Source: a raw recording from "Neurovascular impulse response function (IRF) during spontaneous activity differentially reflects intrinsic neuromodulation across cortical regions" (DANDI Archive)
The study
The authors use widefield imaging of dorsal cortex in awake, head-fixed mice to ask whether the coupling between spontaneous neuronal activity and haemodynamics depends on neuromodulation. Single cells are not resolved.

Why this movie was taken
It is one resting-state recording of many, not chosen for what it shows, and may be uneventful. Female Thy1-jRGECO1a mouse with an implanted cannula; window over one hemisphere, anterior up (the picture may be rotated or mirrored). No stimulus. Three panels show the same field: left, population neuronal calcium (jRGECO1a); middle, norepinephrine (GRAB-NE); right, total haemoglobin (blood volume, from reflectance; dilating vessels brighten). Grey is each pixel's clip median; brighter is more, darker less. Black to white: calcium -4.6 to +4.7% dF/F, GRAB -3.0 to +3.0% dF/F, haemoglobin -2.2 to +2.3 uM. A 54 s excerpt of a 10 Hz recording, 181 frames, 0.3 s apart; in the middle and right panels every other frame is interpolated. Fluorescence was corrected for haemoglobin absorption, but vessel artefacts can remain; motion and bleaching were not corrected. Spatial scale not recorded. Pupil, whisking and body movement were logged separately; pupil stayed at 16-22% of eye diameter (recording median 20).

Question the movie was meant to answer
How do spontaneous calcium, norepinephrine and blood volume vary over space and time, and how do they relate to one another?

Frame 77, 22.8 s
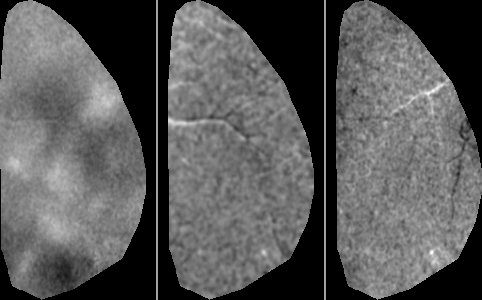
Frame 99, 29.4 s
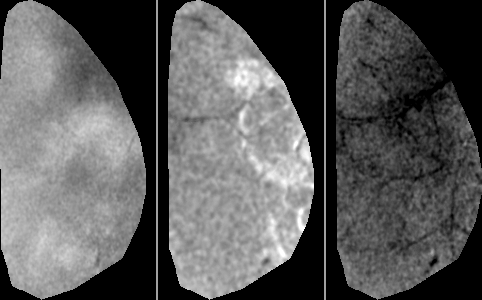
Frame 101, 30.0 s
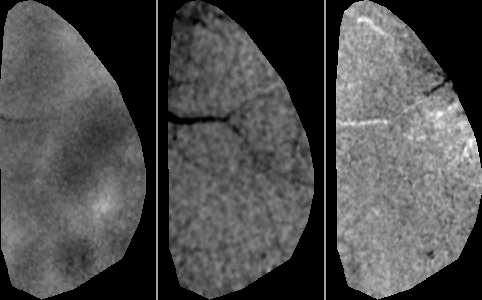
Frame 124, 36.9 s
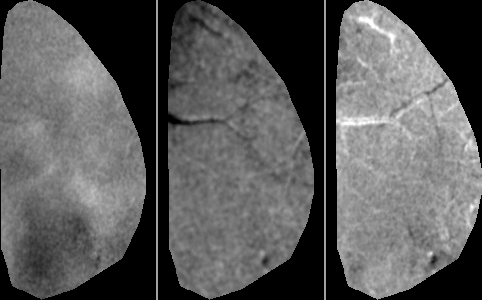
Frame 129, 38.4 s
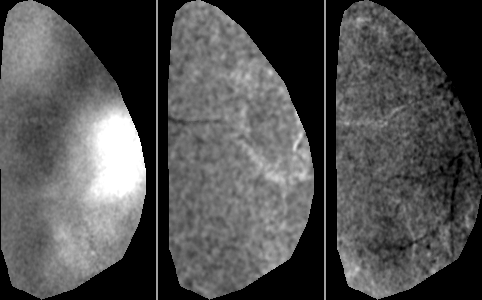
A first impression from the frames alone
A posterior area enters its own brief off-state within a stable sharp border. Seen: a compact patch falls well below median in much the same place at 22.8, 29.1, 32.4, 46.2 and 52.2 s, while neighbours are active or near median; the notes add 17.4, 34.5, 41.7 and 53.4 s. At 52.2 s it is below the display range, and it takes part in a broad burst by 53.7 s. The calcium drop is not mirrored by a comparable patch in GRAB-NE or haemoglobin, so blood absorption is an unlikely cause. Inference: one area, or one thalamocortical loop, may switch between up and down states independently of its neighbours in a quiet mouse with a small pupil. Spontaneous visual-cortex oscillation of about 5 Hz, sampled every 0.3 s, could appear as irregular on/off flips.

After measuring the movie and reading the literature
A likely visual area rises and falls alone
In one resting mouse, a round patch at the back of the cortex, probably visual cortex, repeatedly dims for under half a second more than its surroundings, but it brightens about as often, so it looks like ordinary area-wide fluctuation rather than a special "off" state.

The first reader proposed that one posterior area, perhaps visual cortex, has its own off-state inside a sharp, fixed border. What cannot be tested comes first: there is no retinotopy to name the area, no spike recording to show silence, and no native-rate movie to show a 3-6 Hz rhythm.

The drops are real. Five of the nine listed times show the patch 4.1-4.5 % below its median while its surround lies between -1.3 and +0.3 %. Of 13 drops beyond 1.5 SD, 12 last one frame. The lateral edge is stable: in 26 of 26 strong frames it lies within 5 px of the median, against 51 % of quiet frames. No consistent matching patch appears in norepinephrine or blood volume.

The description is too tidy. Four of nine listed events are smaller sub-patches (footprint overlap 0.31-0.40). The medial edge is gradual and wanders. Nearby vessels may sharpen the lateral edge. Independence is partial: patch and surround correlate at 0.66.

Darkness is hardly special. Bright events are as frequent (9 against 13, p = 0.52; 12 against 11 about the median), and their map mirrors the dark one at r = -0.91. Amplitudes form one peak, whereas simulated rare silent periods were detected in 60 of 60 runs. Against this reading, drops are somewhat deeper (4.33 against 3.15 SD) and more complete in outline than rises; skew is slightly negative, with an interval reaching zero; one other movie of the mouse marginally prefers two components; and balanced switching with slow calcium decay would escape my test in 59 of 60 runs. So switching is unsupported, not excluded.

The patch recurs in both other movies of this mouse, including one with a larger pupil, but no equally prominent one appears in two movies of another mouse. The claim covers one mouse.

Processing could contribute. Median subtraction makes 'dark' relative, clipping trims the deepest drops (1.9 % of samples), smoothing blurs edges, and taking every third frame could turn a 3-6 Hz rhythm into irregular flips. Processing is unlikely to create a fixed patch in calcium alone (inference).

The best explanation is graded, area-locked spontaneous activity, probably V1. Closest is cortex-wide voltage imaging of spontaneous 5 Hz bouts in V1 (PMC12894671); calcium fluctuation tracking V1 spiking in continuous states (PMC7758730) and focal awake visual connectivity (PMC5648115) are also published. Nothing firm is left as new. The record does not mention this; the source paper was not found.

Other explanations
Not mutually exclusive; 1 overlaps with the main explanation.
1. A 3-6 Hz visual-cortex rhythm, aliased (about 40 % as contributor). For: 11 jumps over 4 % per 0.3 s and the lowest lag-1 autocorrelation of five discs (0.12 vs 0.18-0.30); spontaneous 5 Hz V1 bouts are published (PMC12894671). Against: Nyquist is 1.67 Hz, so untestable; no significant spectral peak (0.44 Hz, p = 0.10).
2. Local up/down or OFF switching (about 12 %). For: brief, local, slightly deeper and more complete drops, 50/50 alternation with slow decay not excluded. Against: rare OFF periods should give strong negative skew; equally frequent bright events; larger-pupil movie shows the patch. Below-median calcium is not evidence of silence.
3. Haemodynamic, NE cross-talk or motion artefact (about 5 %). Against: no consistent matching patch, both signs, one-frame reversals. Vessels near the lateral-posterior edge and a notch near (265,75) may sharpen the border.
4. Travelling wave within or across the area (about 10 %). For: 4 of 9 listed events are sub-patches. Not testable at 0.3 s. Edge constancy (26 of 26 strong frames) argues against free crossing of the lateral border.
Independence is partial: patch vs ring r = 0.66, patch vs medial r = 0.41, and near-global dimming at 39.0 s (ring -3.06 %).

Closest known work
Nearest: PMC12894671 (passages read): cortex-wide voltage imaging in awake mice; spontaneous and evoked 5 Hz bouts in V1 with co-occurring retrosplenial bouts; cycles of depolarisation then hyperpolarisation. Same: fast, visual-area-confined fluctuation. Differs: voltage, rhythm resolved, atlas V1. Left as new: nothing firm; at most a calcium example in one mouse with NE and blood volume recorded alongside.
PMC7758730 (passages read): widefield calcium tracks V1 spiking; muscimol cuts 3-6 Hz power to 18.7 %; states described as continuous; changes mainly global. Differs: task, power analysis.
PMC5648115 (passages read): Thy1-GCaMP6 connectivity including 0.4-4 Hz; visual map more focal awake. Differs: averaged maps, not events.
PMC4686423 (passages read): thalamic reticular stimulation induces local slow waves and OFF periods (mean 122 ms). Differs: induced, spikes recorded.
PMC6181368 (passages read): the Thy1-jRGECO1a lines; no such event in the passages read.
PMC8018737 (opening only): 5 Hz V1 oscillation after visual experience. PMC5883328 (opening only): arousal effects depend on sensory area.

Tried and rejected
Two-component amplitude model: not preferred in the main movie or 16137804, marginally preferred in 16137808; its power was then checked by simulation. Spectral peak: not significant. Calcium-HbT lag: weak, at most 0.24 at +0.6 s, negative at 1.5-1.8 s; no coupling claim. Mirror patch in NE/HbT: none consistent. Interpolated NE/HbT frames identified from second differences and left out of the lag tests. Same measure on other discs finds local events elsewhere (barrel-like: 15 bright, 3 dark frames beyond 2 %), mostly bright, so the measure works. Edge in quiet frames used as null for border constancy.

